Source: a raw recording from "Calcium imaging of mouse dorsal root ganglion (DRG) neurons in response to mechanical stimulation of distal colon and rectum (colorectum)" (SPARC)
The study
Colorectum, spinal nerves and DRGs (T12 to S1) are removed together from mice whose VGLUT2 sensory neurons express GCaMP6f (brighter when calcium rises). The authors apply mechanical and chemical stimuli to the colorectum to characterise its afferents and map where their cell bodies lie.

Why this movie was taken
It is one of many recordings covering different ganglia, mice and stimuli, not chosen for what it shows. It is a widefield recording of a live ex vivo L2 ganglion, still connected to the colorectum, from mouse 20200910 (saline group). The file name gives the stimulus: graded distension, steps from 15 to 60 mmHg; onset times are not recorded. Only a small share of a ganglion's neurons serve the colon. Left: fluorescence as deposited, reduced in size. Right: the same field, aligned, showing each spot's rise over baseline relative to its surroundings (black none, white 5%), lightly smoothed in space and time. The right panel hides field-wide changes; focus shifts, movement or debris can light it up, and rings or crescents are probably dust. 106 frames, one kept in 2 of 211, so brief events can be missed. No time stamps; frame rate and scale unknown (complete recordings of this series last about 30 to 35 s).

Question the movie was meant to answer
Do any cells in this ganglion change fluorescence during colorectal distension, and if so which, when and for how long?

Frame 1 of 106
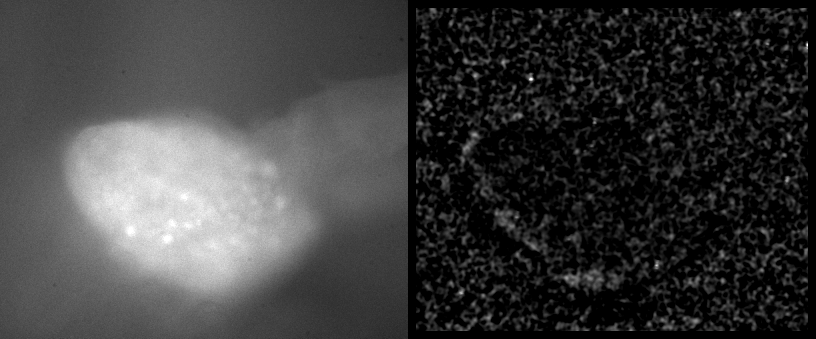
This is a living L2 dorsal root ganglion, a capsule packed with sensory cell bodies, with a paler nerve or root trunk leaving one end. Each neuron is pseudounipolar: one branch of its axon runs to the periphery and the other toward the spinal cord. Any that serve the colorectum at this level probably reach it through the lumbar splanchnic nerves, but they are likely to be few: in mouse tracing, distal-colon neurons lie mostly in L6, with far fewer in S1 and T13 to L1 (PMC11263295). Stretch of the gut wall opens mechanosensitive channels in their endings, and the resulting spikes travel to the ganglion. Where spikes invade the soma, voltage-gated calcium channels open and GCaMP6f brightens within a fraction of a second, then returns to baseline over one to two seconds in DRG somata (PMC6513768). Distension from 15 to 60 mmHg therefore asks which somata receive stretch-driven spikes, and whether they fire briefly or throughout.

For now the ganglion shows no convincing response. VGLUT2-lineage neurons give a diffuse glow, and a handful of somata stand out, mostly in the half away from the trunk. They are bright without rising over baseline, so they probably have high GCaMP expression or raised resting calcium, perhaps from injury, rather than current firing. The faint rises follow the ganglion's margin in patches broader than single cells, which fits slight tissue movement better than neuronal activity.

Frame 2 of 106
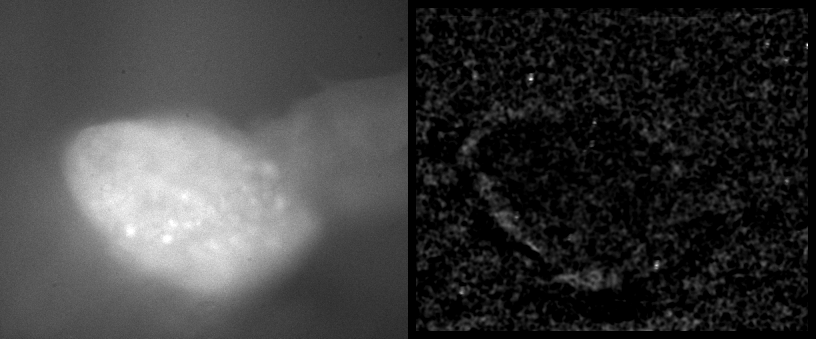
No neuron in the ganglion has visibly responded over this interval, which is probably about a third of a second. The bright somata keep the same glow and none rises over its own baseline. This supports reading them as cells with high GCaMP or high resting calcium rather than cells that have just begun to fire.

The rise along the margin is now a more continuous narrow band, following the end away from the trunk and one flank. Neighbouring neurons are unlikely to brighten together in a thin strip that traces the capsule. The ganglion itself has not moved between these two frames, so the band is not a new shift either. It more likely shows that the capsule edge rests in a slightly different place or focus from the one the movie's baseline reflects, and it looks cleaner only because the flicker has dropped. Nothing here ties it to distension. The colon may not yet be distended, or any stretch so far may have driven too few spikes into these somata to raise calcium detectably.

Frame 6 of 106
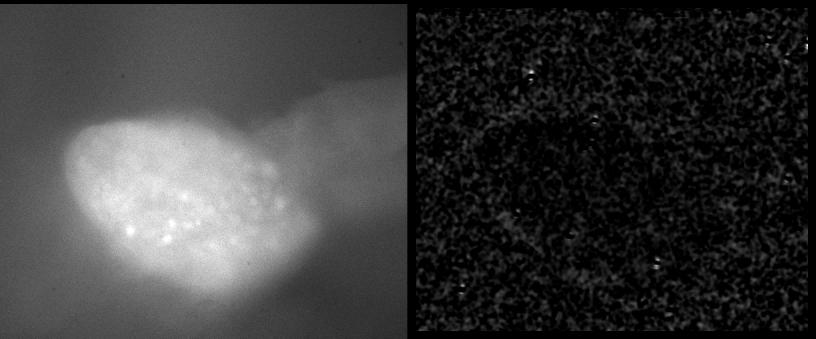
The ganglion begins to move near the end of this interval, and none of its neurons has visibly begun to fire. It lies still through the first steps, then is carried almost half a soma width in probably about half a second. The rise along the capsule holds while the tissue is still, weakens along its whole length as the tissue moves, and is almost gone by the end. That is no slower than GCaMP6f fades after firing, so timing alone cannot exclude calcium clearance. However, the band fades as one strip without resolving into somata and in step with the displacement, which favours tissue movement. A frame shift now visible at the image edge confirms physical displacement.

The bright somata keep their resting glow and show no sustained rise, so colonic input has not yet raised their calcium detectably. The movement could reflect a tug as the colon begins to fill, but that is a guess; a bump to the preparation would look the same.

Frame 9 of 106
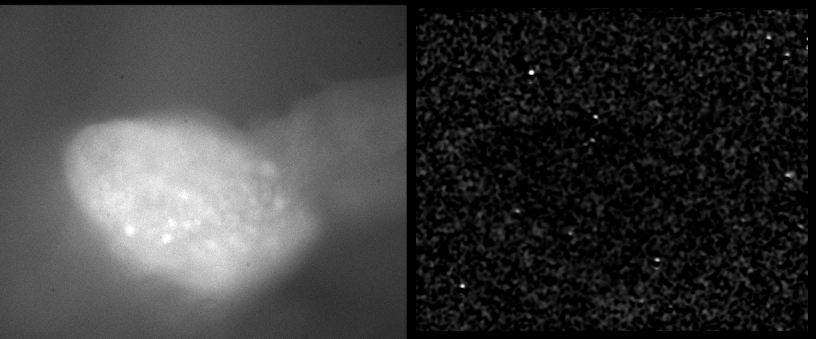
No neuron in the ganglion visibly responds to colonic stretch over this interval, probably about a second. The bright somata keep their resting glow without clearly rising over baseline, and the band along the capsule has not returned. If splanchnic afferents are already firing, their spikes are not raising somatic calcium enough to show here.

The new compact points of rise could pass for responding cells, but they are almost certainly not neurons. Several lie outside the ganglion or over the trunk, many are paired with a dark spot on the same side, and some match dark specks in the raw image. They are most likely dust fixed in the optics, displaced when the moving tissue is aligned.

Their paired bright edges become mostly one-sided and then hold, as the ganglion shifts slightly further, to about half a soma width, and stays there for now. A pull from the filling colon is possible, but a knock to the preparation would look the same.

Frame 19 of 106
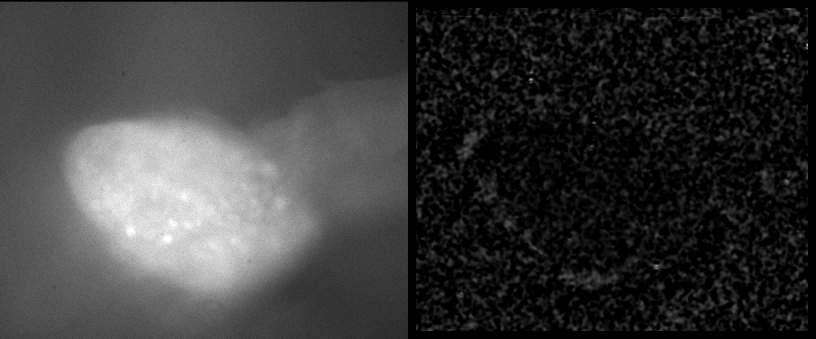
The ganglion holds its shifted position for most of this interval, then moves back to its starting position near the end, and no neuron visibly fires. The dust points keep nearly constant brightness for probably about two and a half seconds, then almost vanish together within roughly half a second. As they fade, the faint rise along the capsule returns in patches at the end away from the trunk and along the adjoining flank. The first frames had the same pairing, a marginal band without dust points, so the rise follows the ganglion's position and is even less likely to be firing.

Counted from its onset, the displacement lasted probably about four seconds. A steady hold with a quick start and a quick release could reflect a passing tug from the distended colon through its nerves, but a bump or bath flow could do the same.

The brightest soma sits very slightly above baseline, by less than 1%, while the ganglion is displaced and loses this on the return. That is close to the flicker and goes with position, so any stretch so far has produced no convincing somatic calcium response.

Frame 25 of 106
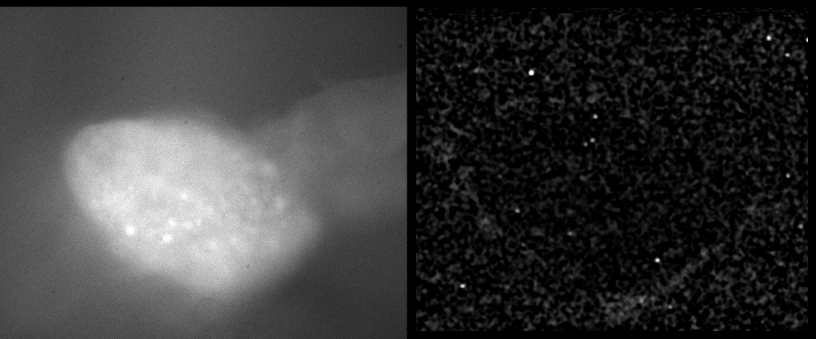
The ganglion stays near its starting position for about a second, then is displaced again in probably well under a second, and no neuron visibly fires. The rise along the capsule strengthens and holds, then fades as one strip while the dust points reappear. This second alternation strengthens the case that the rise follows position rather than calcium. One part of the rise is a thin, straight line on the flank, too narrow for a soma and more like a capsule fold or fibre edge. A new faint band on the flank nearer the trunk suggests the ganglion has also tilted, or moved further than before.

Points over the ganglion appear in step with those outside it, and none lies on a bright soma that has risen, so they are dust too.

Repeated displacement could reflect intermittent colonic pull, contraction or pressure steps, but pump or bath movement would also repeat. Any stretch has still produced no detectable somatic calcium response.

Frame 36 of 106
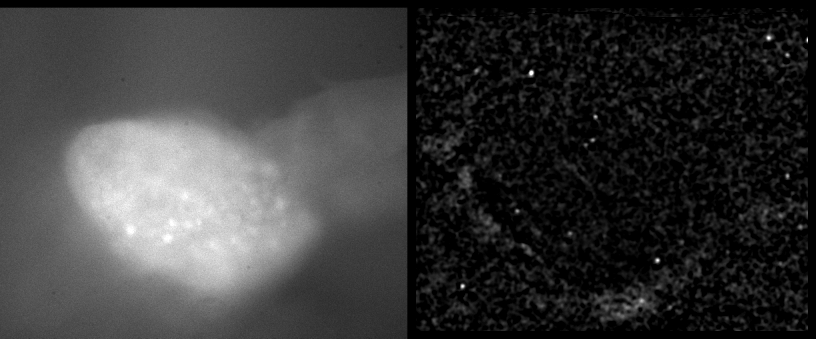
The ganglion stays in its displaced position for probably about three and a half seconds while its outline keeps creeping slightly, and no neuron convincingly fires. The dust points hold nearly steady, so the tissue has not gone back. Yet a rise at the end away from the trunk and along the adjoining flank appears within the first second and then persists, patchy and fluctuating. My earlier rule that a marginal rise and the dust points alternate was therefore too simple; they can coexist, probably because tilt or focus change adds to sideways shift.

The rise still does not look neuronal. It lies at or just outside the capsule, where there are few or no somata, and by the end part of it borders a dark strip on its inner side, as expected when a bright edge moves or blurs outward.

The brightest soma carries a weak rise of about 1% through this hold, as it did more faintly during the first displacement, and a modestly bright cell nearer the trunk rises slightly by the end. Stretch-driven spikes could do this, and so could a small change of focus, because the rises come with the displaced position. The other bright somata show no comparable rise.

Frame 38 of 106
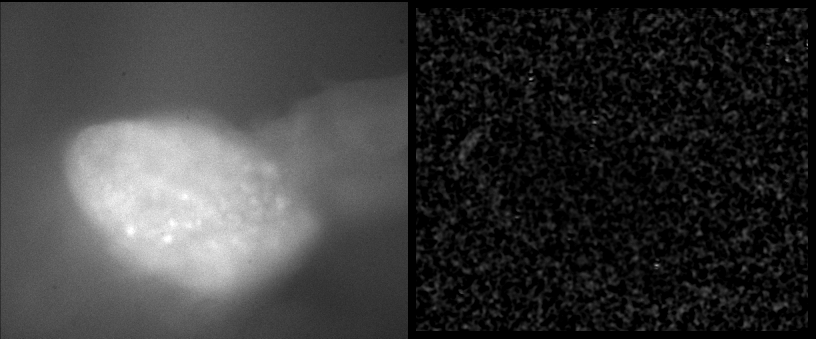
The ganglion is moving back from the displaced position it had held, and no neuron visibly fires. The shift takes probably about half a second: the dust points weaken first, then break into short stacked dashes along one axis, as expected if the tissue slides quickly past specks fixed in the optics. The image border shifts along the same axis, which supports real displacement.

The patchy rise along the capsule weakens over the same steps and is nearly gone by the end. Losing it together with the dust marks again points to movement rather than calcium clearance in a group of neurons. What remains is a faint crescent along the capsule at the end away from the trunk, much wider than one soma, so probably a moving edge.

The weak rises on the brightest soma and on the cell nearer the trunk fall in the same steps. GCaMP6f usually needs one to two seconds to recover in DRG somata (PMC6513768), so a fall this closely tied to the slide fits refocusing better. A quick release after a slow creep could mean the colon is relaxing, but a bump or bath movement would look the same.

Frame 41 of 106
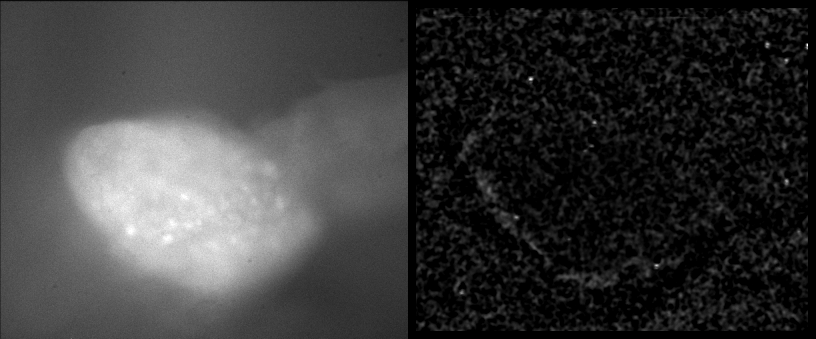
The ganglion finishes its return to the starting position and rests there, and no neuron visibly fires. The band along the capsule reappears within one step, probably about a third of a second, at the end away from the trunk, on the adjoining flank and along the next stretch of margin, and then holds for roughly another half second or more. The dust points recover only partly, as single marks.

GCaMP6f can also brighten this fast, so speed alone does not exclude firing. But the same band and the same thin straight line on the flank were present in the first frames and during the last rest, each time the ganglion lay in this position. That is what a capsule edge would do, and groups of neurons would not fire only when the tissue is at rest.

The weak rise on the brightest soma stays low now that the ganglion is back, and the other bright somata are flat. The displacement that has just ended lasted about as long as the first, probably a little over four seconds, which suggests a timed stimulus more than a chance knock.

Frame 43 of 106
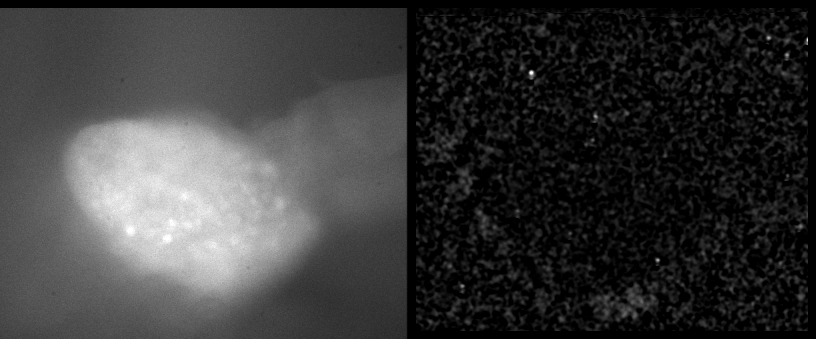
The ganglion is displaced for the third time, slightly further than before, and no neuron visibly fires. The movement comes in two steps over probably about two thirds of a second. First the marginal rise fades along its whole length, the thin line weakens and the dust points dim or split. Then the ganglion jumps to a new position: the dust specks and image border slide together relative to the tissue, leaving a wide blank strip. The three displacements have begun at even intervals, probably a little under six seconds apart.

After the jump, a rise returns as broad, diffuse patches at or just beyond the capsule, and the thin line is gone. Patches much wider than a soma, in a place with few or no cell bodies, fit light spreading from a tilted or defocused edge, not firing.

The brightest soma brightens weakly with the jump, as it did before. Such regular timing suggests the pressure steps themselves are moving the ganglion, probably by pulling on its nerve as the colon fills; in this group's published protocol, 15, 30, 45 and 60 mmHg are each applied for five seconds (PMC6513768). A knock would not be expected to repeat so evenly.

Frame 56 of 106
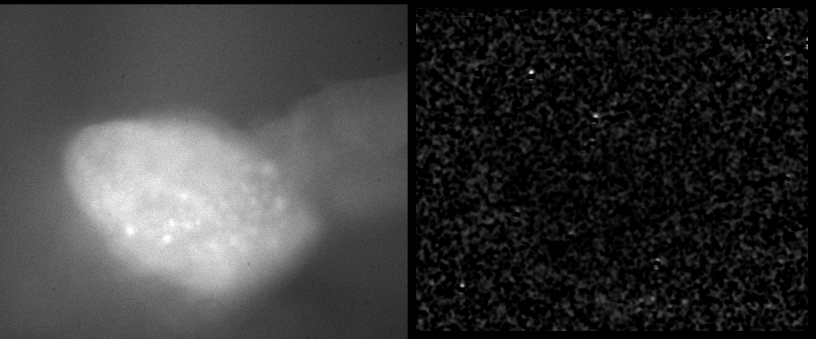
The ganglion stays displaced for most of this interval, probably about four seconds in all, creeping back as it does so, then slides part of the way home, and no neuron convincingly fires. The capsule rise first strengthens within about half a second, along the end away from the trunk and both adjoining margins, then fades gradually over roughly three seconds. A faint thin flank line returns with it for a time.

That fade is slower than GCaMP6f decay after a single burst, although tapering firing could prolong it. However, at its strongest the band borders a dark strip on its inner side and never resolves into somata, so a slowly relaxing or refocusing edge fits better. In the last step the dust points split into stacked dashes as the image border retreats, marking a quicker slide.

The brightest soma and the cell nearer the trunk again rise by about 1% and sink as the ganglion creeps back. A calcium response that adapts during the stretch could do this, but so could focus following position. The creep itself could mean the colon wall relaxes under pressure or that the nerve slips a little.

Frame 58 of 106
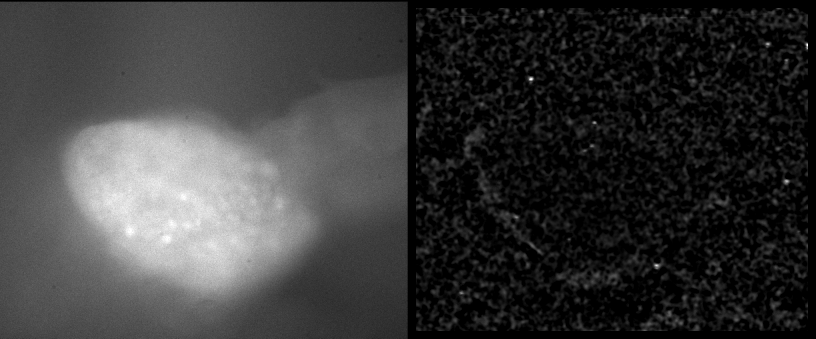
The ganglion completes its slide and settles near its starting position, and no neuron visibly fires. Over probably about two thirds of a second, the stacked dust dashes mostly collapse back into single points and the blank strip at the image border narrows further, so the tissue is slowing down.

As it settles, the rise along the end away from the trunk and the adjoining flank returns in the first step and sharpens in the second, together with the thin straight line. GCaMP6f could brighten this fast, but the same line and strip recur whenever the ganglion lies in this resting position, so the capsule edge remains the better reading. A broader, grainy patch near the next stretch of margin could overlie somata, but it is many cells wide and resolves into none.

The weak rises on the brightest soma and on the cell nearer the trunk are gone again. If the third displacement marked a pressure step, its release has left no lasting calcium response in either cell.

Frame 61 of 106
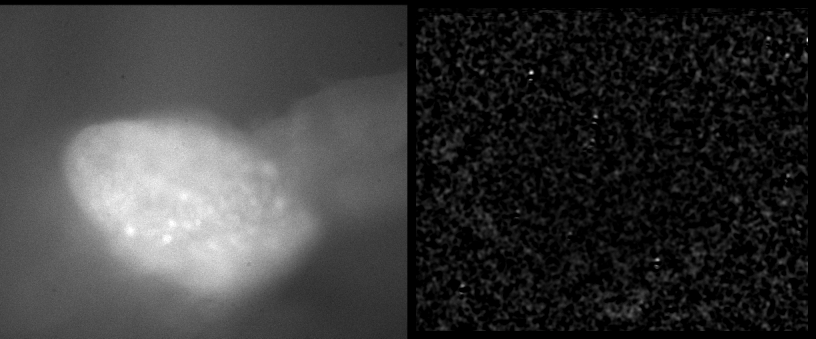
The ganglion rests only briefly, then is carried off for the fourth time, and no neuron visibly fires. The capsule rise and thin flank line hold for roughly a third of a second, then weaken together. Within about another two thirds of a second both are almost gone, while the dust points split into short dashes and the blank strip at the image border widens again.

This repeats the start of each earlier displacement, where the marginal rise faded as the ganglion left its resting place. GCaMP6f could decay this fast after a burst, but a fade shared by the whole margin and a line thinner than a soma, in step with displacement, fits movement better. The faint, broad haze left at or just beyond the capsule is many cells wide and resolves into no somata.

The bright somata keep their resting glow. This onset again comes probably a little under six seconds after the last. Four evenly spaced displacements match the four steps of a graded distension, so pressure steps pulling on the nerve are now a better explanation than colonic contractions or a chance disturbance of the bath.

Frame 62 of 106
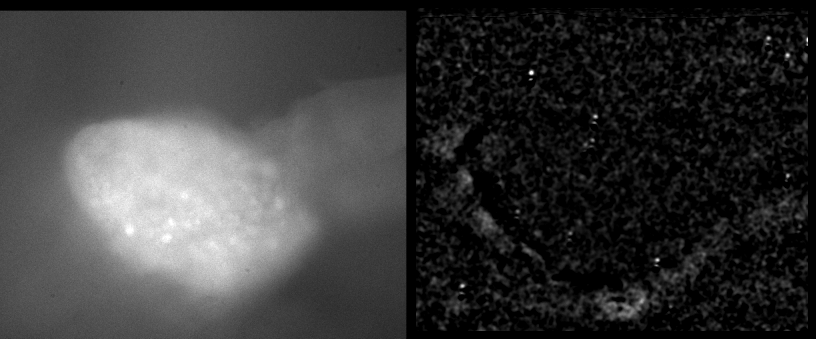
The ganglion has jumped further than at any earlier point, about one soma width from rest, and no neuron convincingly fires. In one step, probably about a third of a second, the blank strip at the image border widens and the dust dashes brighten. A rise appears along the end away from the trunk and the adjoining flank, and extends faintly round the next margin toward the trunk. If the displacements mark pressure steps, the largest should be the highest pressure.

A broad dark strip has opened just inside the rise. Neurons firing together would brighten without dimming their inner neighbours, so this pairing fits a bright edge moved or blurred outward.

A faint soma-sized spot appears on the brightest soma and arrives with the jump. The same cell rose weakly in each earlier displacement, so it is following the ganglion's position. It would count as calcium entry only if it rose or fell while the tissue held still.

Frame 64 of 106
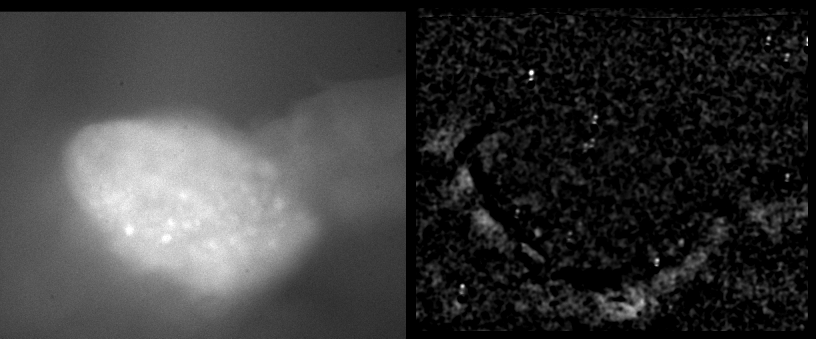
Two L2 somata brighten as the ganglion reaches its furthest position, but their rises probably come from refocusing rather than a calcium response. The spot on the brightest soma becomes clear within probably a third of a second and is still there a step later. A second appears over a modestly bright cell toward the trunk. Neither forms the stacked pairs that mark the dust, and both coincide with visible cell bodies, so stretch-driven spikes opening somatic calcium channels would fit.

However, the same two cells rose weakly during earlier displacements and lost it on each return. They are stronger now, up to about 2%, as the ganglion is displaced further. A third cell near the second also brightens slightly, while another soma close to the trunk dims. Neighbouring cells changing in opposite directions is what tilt or a focus change would do as some somata come into focus and others leave it. The capsule rise and the dark strip inside it strengthen over the same steps. A real response could still be added to the change in focus, since both would follow the same stretch.

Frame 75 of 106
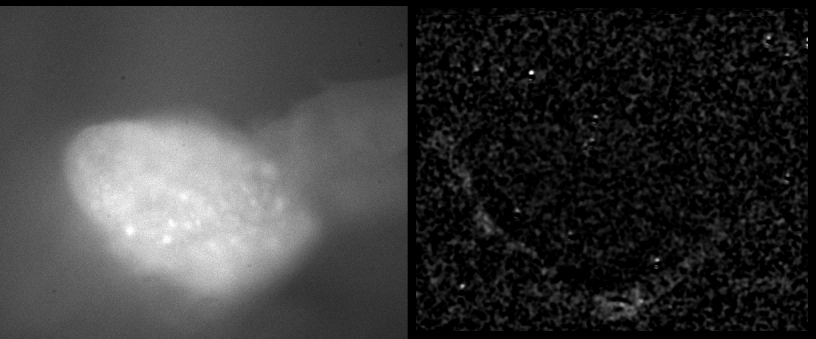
The two brightened somata hold their rises for as long as the ganglion stays displaced, probably nearly four seconds, and lose them only as it slides back. The image border barely moves during the hold, and neither cell shows a clear burst or fade of its own. The spot on the brightest soma narrows beside the dark strip toward the end, but it is still there until the slide begins. A slowly adapting afferent, one that fires throughout a stretch, could in principle give such a plateau.

The release argues against that. The ganglion moves back within about two thirds of a second; the blank border narrows, the capsule rise and its dark strip collapse, and both spots fade with them and not visibly later. In DRG somata GCaMP6f usually takes one to two seconds to recover (PMC6513768), so calcium should have outlasted the movement. Refocusing of two bright cells is therefore the better reading.

The soma close to the trunk that dimmed stays dim through the hold, and no other soma rises and decays independently of the movement.

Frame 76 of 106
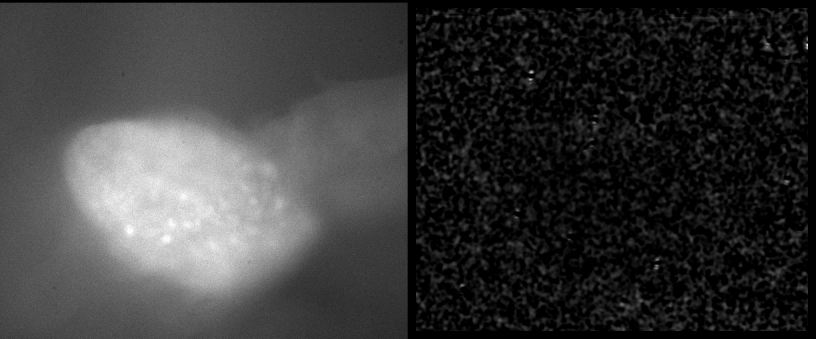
The ganglion continues its slide back toward its starting position, and no neuron visibly fires. Within one step, probably about a third of a second, the blank strip at the image border narrows by roughly half again and the dust points dim and split into pairs. The capsule rise all but disappears along the end away from the trunk and the adjoining flank, leaving only a faint remnant at the next margin. GCaMP6f could fade this fast after a burst, but the whole margin fading in step with displacement again fits a moving edge.

The two somata that had brightened are back near baseline, with no tail outlasting the slide, and the other bright somata keep their resting glow. A cell that had fired through the stretch should still be dimming at this point. The fourth displacement lasted about as long as the others, so the slide probably marks release of the last pressure step, although no pressure trace confirms it.

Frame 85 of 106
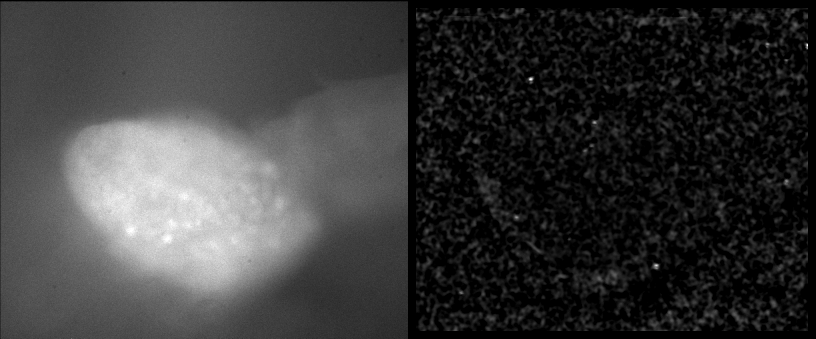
The ganglion finishes its slide and then stays almost still for probably about two and a half seconds, and no neuron visibly fires. The paired dust marks merge into single points within the first second, then hold position with only modest flicker. The capsule rise returns faintly and in patches at the end away from the trunk, on the flank and at the next margin. The thin flank line comes back with it, as it has each time the ganglion rested here.

Neither of the somata that brightened during the displacements rises again, and the other bright cells stay flat. This is what refocusing predicts, because the cells are back in their resting place. It also shows no afterdischarge, the continued firing some afferents show once stretch has ended. If the four displacements marked the four pressure steps, the colon is probably no longer distended, so silence here does not test for slowly adapting afferents.

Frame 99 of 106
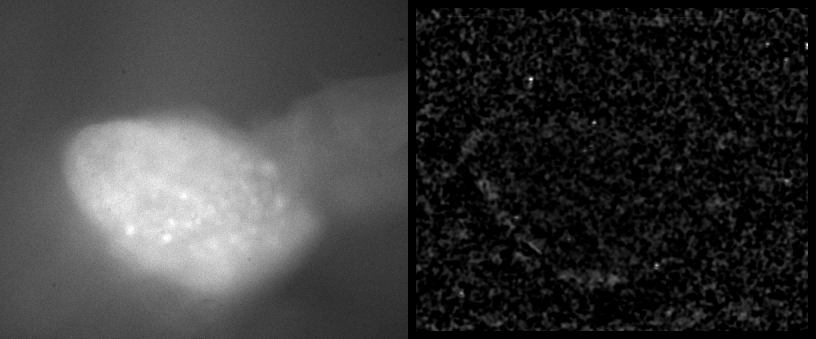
No L2 neuron visibly fires over probably a little more than four seconds, the longest still spell in the movie so far. Neither soma that brightened with the displacements rises again and the other bright cells stay flat. Even a short burst should leave calcium raised for about a second or more, so it should span several of these frames if strong enough to detect. Both cells therefore stay quiet exactly when the tissue does, as refocusing predicts.

The capsule rise persists in patches at the end away from the trunk, on the flank and at the next margin, while the thin flank line sharpens toward the end. This is the pattern the ganglion has shown in each rest. Slow creep or focus drift of a small fraction of a soma is the likeliest reason that it strengthens, since the rise still resolves into no somata.

No fifth displacement follows, although more than the usual interval has passed, so the stimulus sequence has probably ended. Silence now says little about stretch-sensitive afferents; it shows only that these somata have no detectable spontaneous firing.

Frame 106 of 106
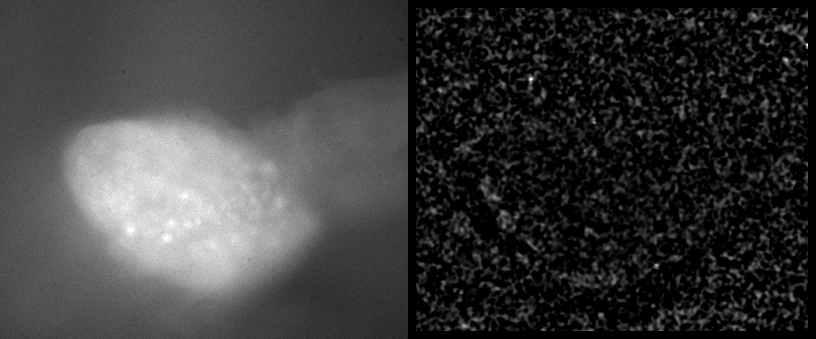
The ganglion ends the recording still and with no L2 neuron visibly firing. Over these last two seconds or so, neither soma that brightened with the displacements rises again and the other bright cells stay flat.

The capsule rise strengthens along the flank about halfway through, with a dark strip on its outer side, the opposite of the displaced position. The first frames looked the same, so the ganglion has ended close to where it began. Calcium entry into somata would not darken the space outside the capsule. The grain in the final frame is probably from less averaging at the movie's end, not widespread activity.

Overall, this ganglion moved four times, at even intervals and for similar times, as expected if each pressure step pulled on it, but it shows no confirmed neuronal response. The two somata that rose did so in all four displacements and fell with each release, so refocusing explains them better than firing. A weak response hidden beneath the movement cannot be excluded, and without the pressure trace the link to distension remains an inference.

